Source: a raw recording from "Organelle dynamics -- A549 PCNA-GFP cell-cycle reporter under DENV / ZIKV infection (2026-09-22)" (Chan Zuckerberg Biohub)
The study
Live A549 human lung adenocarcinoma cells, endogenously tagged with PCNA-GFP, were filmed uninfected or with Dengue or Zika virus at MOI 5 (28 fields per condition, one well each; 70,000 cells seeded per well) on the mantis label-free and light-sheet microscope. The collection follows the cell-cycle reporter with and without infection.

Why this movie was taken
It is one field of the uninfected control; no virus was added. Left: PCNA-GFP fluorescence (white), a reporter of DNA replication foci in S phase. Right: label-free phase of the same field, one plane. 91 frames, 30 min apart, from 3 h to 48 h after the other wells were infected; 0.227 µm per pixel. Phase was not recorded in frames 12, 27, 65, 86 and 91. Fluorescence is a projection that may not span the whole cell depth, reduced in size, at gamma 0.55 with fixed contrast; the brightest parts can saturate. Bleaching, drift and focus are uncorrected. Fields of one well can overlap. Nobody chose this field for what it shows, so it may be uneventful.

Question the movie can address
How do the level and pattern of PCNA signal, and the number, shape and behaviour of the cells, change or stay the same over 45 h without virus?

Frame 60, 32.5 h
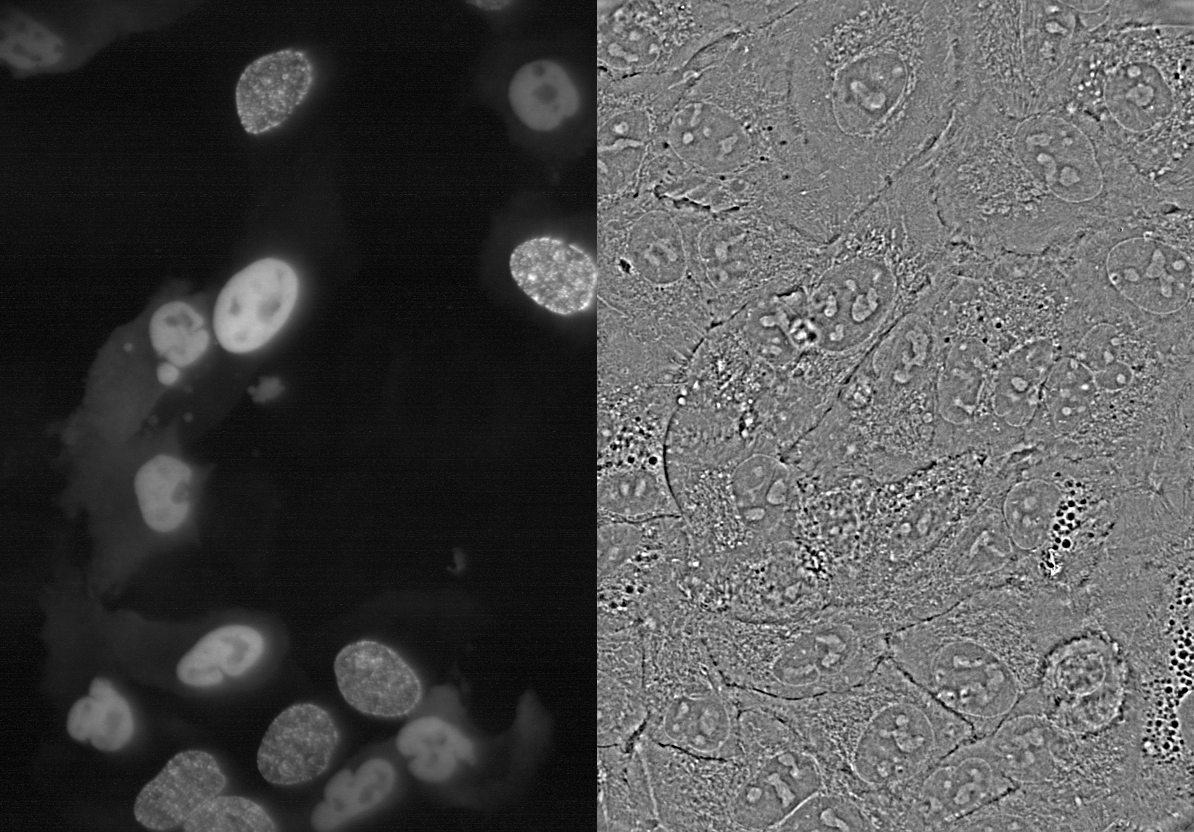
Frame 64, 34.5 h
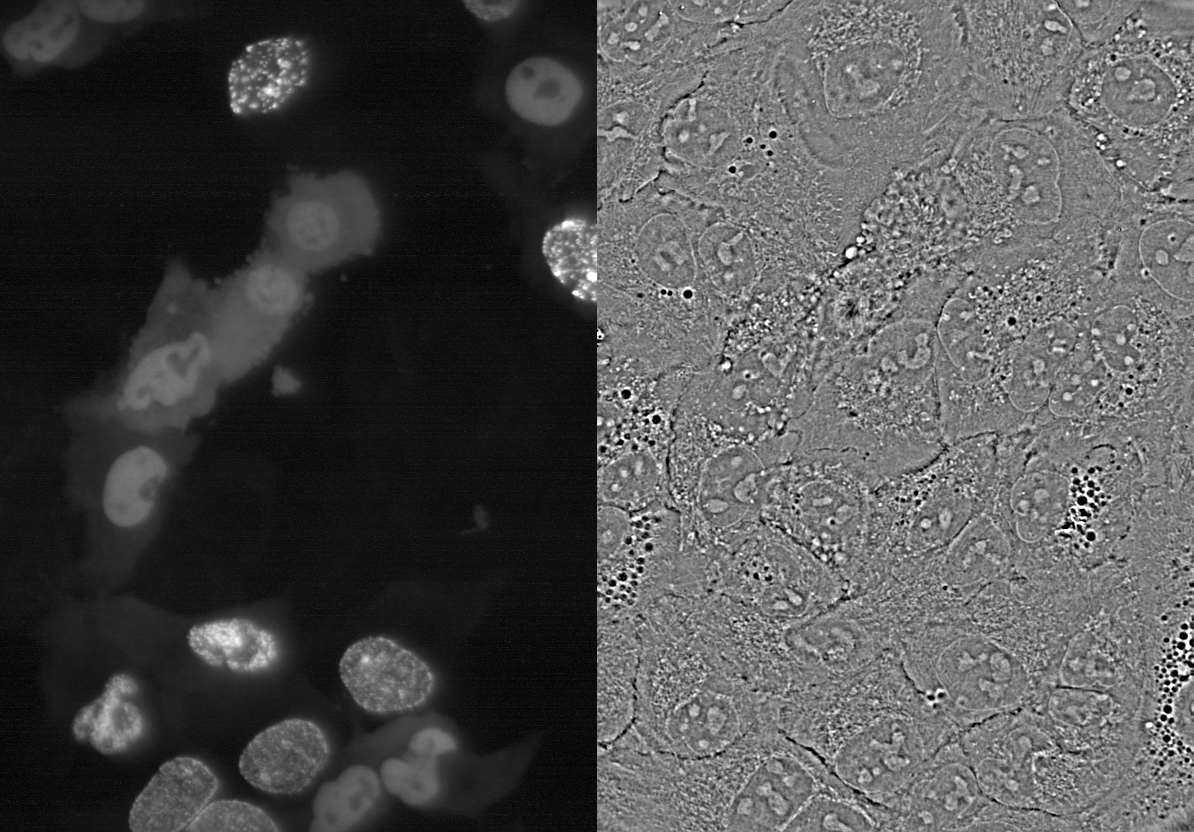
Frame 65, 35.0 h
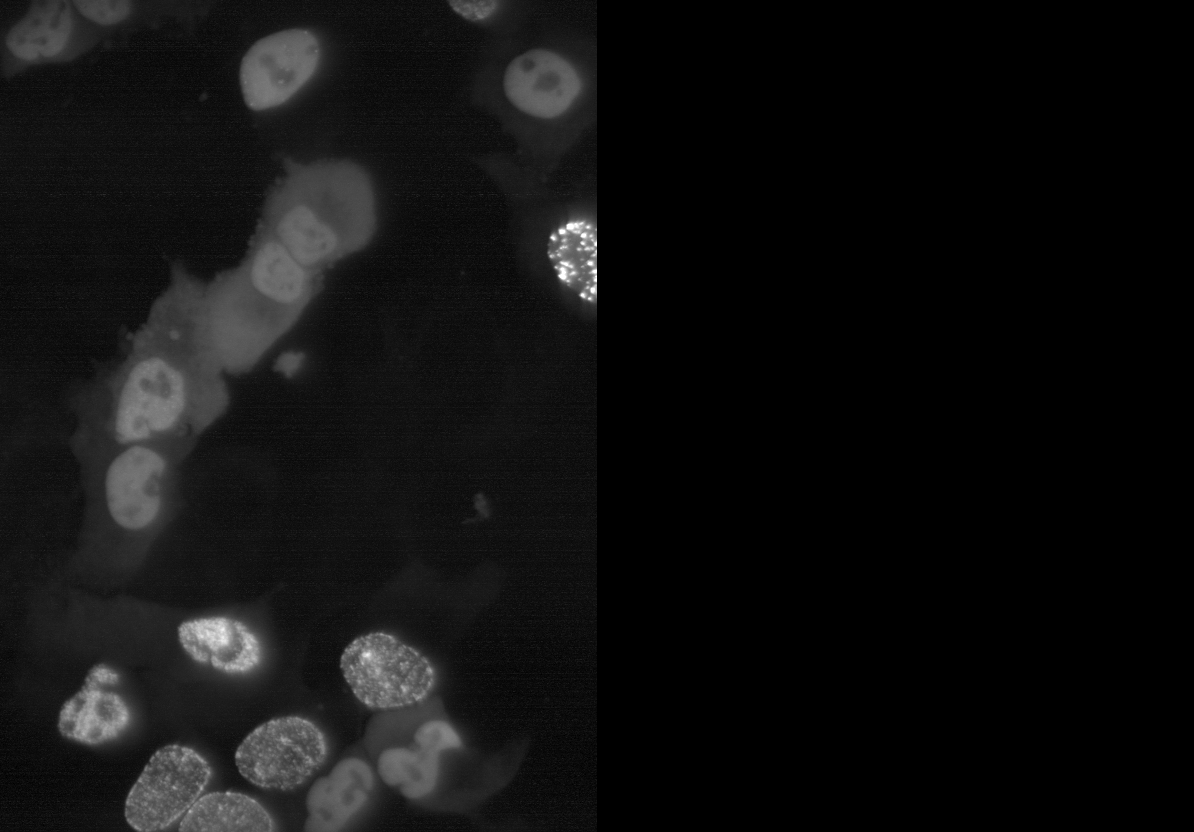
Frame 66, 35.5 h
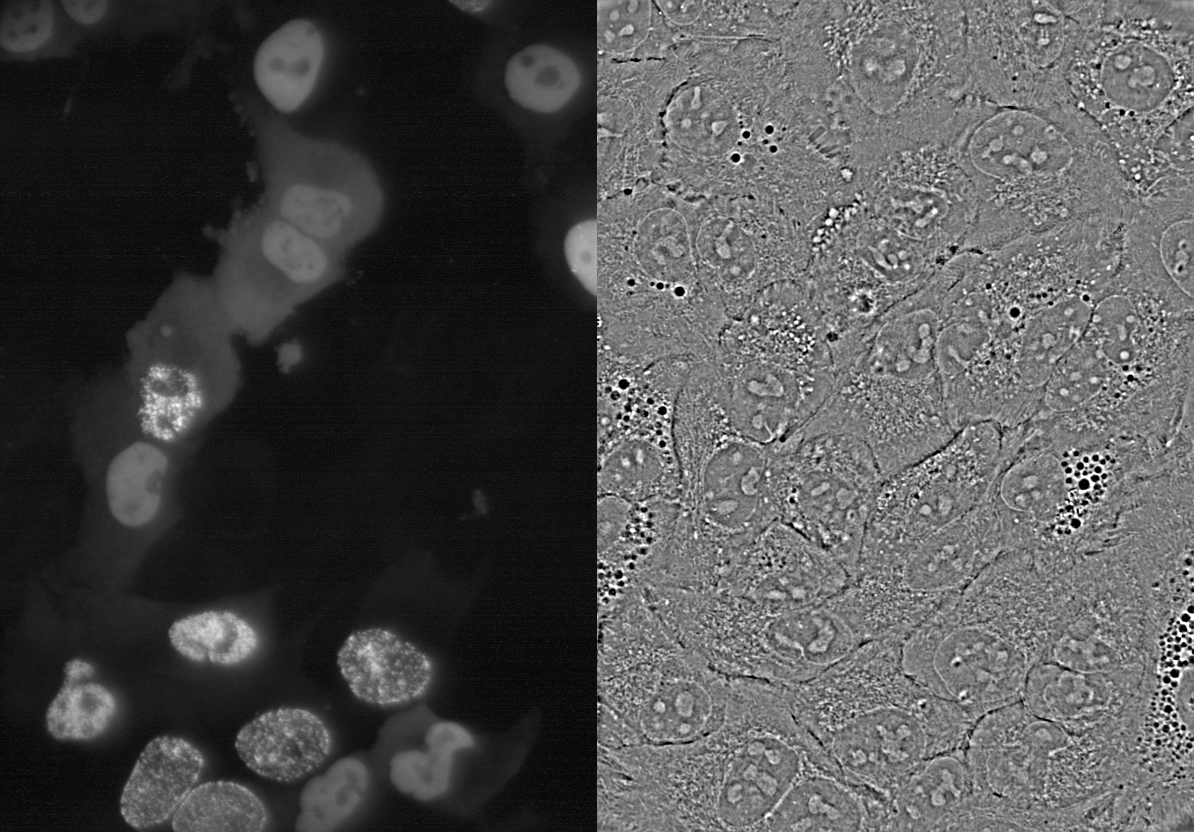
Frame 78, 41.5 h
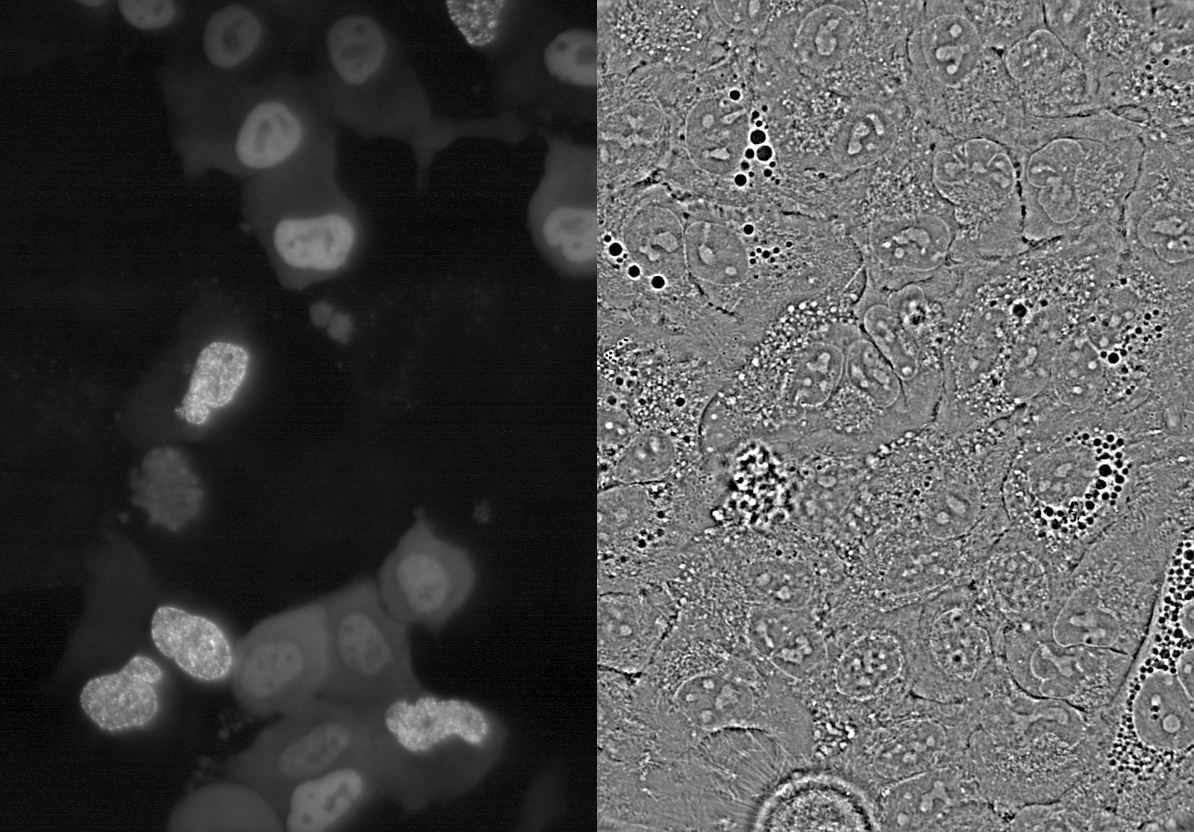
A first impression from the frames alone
In the pairs that diverge, the more misshapen nucleus is the one that enters S phase. In all three pairs where one sister replicates and the other does not, the replicating nucleus is the more folded or lobed one, and it looks deformed before its PCNA foci appear. The upper left-hand nucleus is bent at 33.5-34.5 h and has foci at 35.5 h. The lower-right nucleus is crescent-shaped or folded at 34.5-35.5 h and is replicating by 37.0 h. The central daughter is notched and broad at 41.5 h and has foci at 42.0 h. Their rounder sisters stay smooth, and one of them dies. In other systems nuclear stretch or compression can promote cell-cycle entry, so a mechanical push is possible. The reverse is also possible: a cell near S phase, or one born of an uneven division, may simply have a softer or larger nucleus. Three pairs are few, the left-hand sister that died also had a notch, and the lower-left pair (one lobed nucleus, one more oval) entered S together.

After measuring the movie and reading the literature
Misshapen nuclei do not start DNA copying first
In three pairs of sister cells the one with the more irregular nucleus started copying its DNA, but over 17 pairs in five uninfected fields the more irregular sister went first in only 8, so nuclear outline did not predict the order.

The causal tests the idea needs (compression, nuclear height, lamin or YAP readout, the requested 28-field survey) cannot be run on these films. The test that can be run, whether the more irregular sister enters S first, came out against it: 8 of 17 pairs.

In the three named pairs the direction is right. In the 3 h before foci, solidity (1 = smooth) is 0.916 against 0.951 (left), 0.847 against 0.890 (lower right) and 0.966 against 0.980 (central). The details are weaker than stated. The left sister that stays out of S carries a notch throughout, then dies. The lower-right sister is itself lobed, and was the more deformed of the two some hours earlier. The central notch is obvious only once foci are present.

Four more control fields and one Zika field were opened, sister pairs tracked and outlines checked by eye. Early outlines turned nucleoli at the rim into false notches, so they were redone using only frames before onset. The less regular sister entered first in 8 of 17 pairs, 7 of 12 with large gaps, and 5 of 14 without the three pairs that suggested the idea. Across three thresholds and three time windows the count stayed between 7 and 10 of 17; with divisions in view and source pairs removed it was 3 of 11 at the main setting. The measure does separate lobed from smooth nuclei, but 17 pairs cannot exclude a weak effect.

Counterexamples need no measurement. In field 0045 a smoother nucleus enters about 2.5 h before its folded sister, and a smooth oval enters while its notched sister waits. In field 0140 a many-lobed nucleus never enters while its probable sister does. Against my reading, one pair in field 0140 agrees clearly, and one crowded pair in field 0045, left out of the count, agrees by eye.

First entrants tended to be less elongated and to hold more nuclear PCNA, both uncorrected. The first does not favour stretch; the second is expected of a protein that rises before S.

These are 2D projections: folds seen edge-on and height are lost, so a link through flattening remains untested. Onset and sisterhood were scored by eye, unblinded, and the fields share a well.

The record reports none of this and has no paper. The nearest work opened shows flattening promoting G1-S in HeLa cells and sisters making different decisions in other lines. The best reading is coincidence among three pairs, where lobed nuclei and sister asynchrony are both common. The mechanism is untested, and the conclusion covers only these 17 pairs.

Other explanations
1. Deformation promotes S entry (about 3%). For: upper-left nucleus folded hours before S; published compression work. Against: 8 of 17; very deformed or leaking nuclei not early; first entrants tend to be less elongated. Needs controlled compression, nuclear height and a YAP/TEAD or lamin readout: none can be run here.
2. Cells near S have softer or larger nuclei (about 3%). For: nuclear PCNA total higher in 13 of 17. Against: no area (9 of 17) or solidity bias. Softness not measurable.
3. Unequal division or damage sets both shape and timing (about 4% as a general rule, plausible in single pairs). For: one left sister dies. Against: no consistent shape bias; p21 and DNA damage not recorded.
4. Outline artefact: rim nucleoli and foci make false notches. Real in my first segmentation, replaced; frames from onset on excluded. May explain the central pair's notch, not the other two.

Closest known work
Nearest opened: PMC6726894 (EMBO Rep 2019; passages read): HeLa nuclei flatten from G1 to S, and compression restores G1-S in myosin-II-inhibited cells, through TEAD/AP1. Same: nuclear shape and S entry. Differs: height rather than outline, manipulated populations, no sister comparison in the passages read.
PMC8703172 (2021; passages read): asynchronous proliferation-quiescence decisions between daughters of one mitosis in 3T3 and prostate cancer cells. Same: sister divergence. Differs: G0 reporter; no nuclear shape in the passages read.
Abstracts only: PMC5364389 (S-phase DNA damage, p21 and daughter G1 arrest), PMC5464964 (endogenous PCNA reporter), PMC10329659 (nuclear envelope stress and cell cycle).
Left as new: nothing positive; only a small negative count for outline irregularity in A549 sisters.

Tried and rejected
- First segmentation (Otsu) cut rim nucleoli out as notches and broke up during foci; replaced.
- Dropped: main pair born f3 (both tracks on one nucleus), a field 0045 pair that left the frame, and a crowded field 0045 pair that by eye favours the claim.
- Two highly lobed daughters of one mother in field 0045 (f72) had not entered S by f91; not a sister contrast.
- Ties within about 0.5 h excluded: main lower left; field 0045 f35/36; field 0137 f69/70; field 0213 f36-38 and f53.
- A field 0140 pair first taken as sisters was re-paired from lineage. Three pairs (two in 0140, one in 0137) rest on position, not a seen division; dropping them gives 6 of 14.
- Onsets and sisterhood were read by eye, not blinded; outline values were computed.
- Folded field 0045 nucleus at f41-43: outline unreliable, folding plain by eye.
- Projection, display and time sampling: a 2D projection hides folds seen edge-on and height, and could mask a height effect; gamma was undone but saturation not. Both sisters were processed alike, so this is more likely to add noise than a direction. Frames 30 min apart limit onset to about one frame.

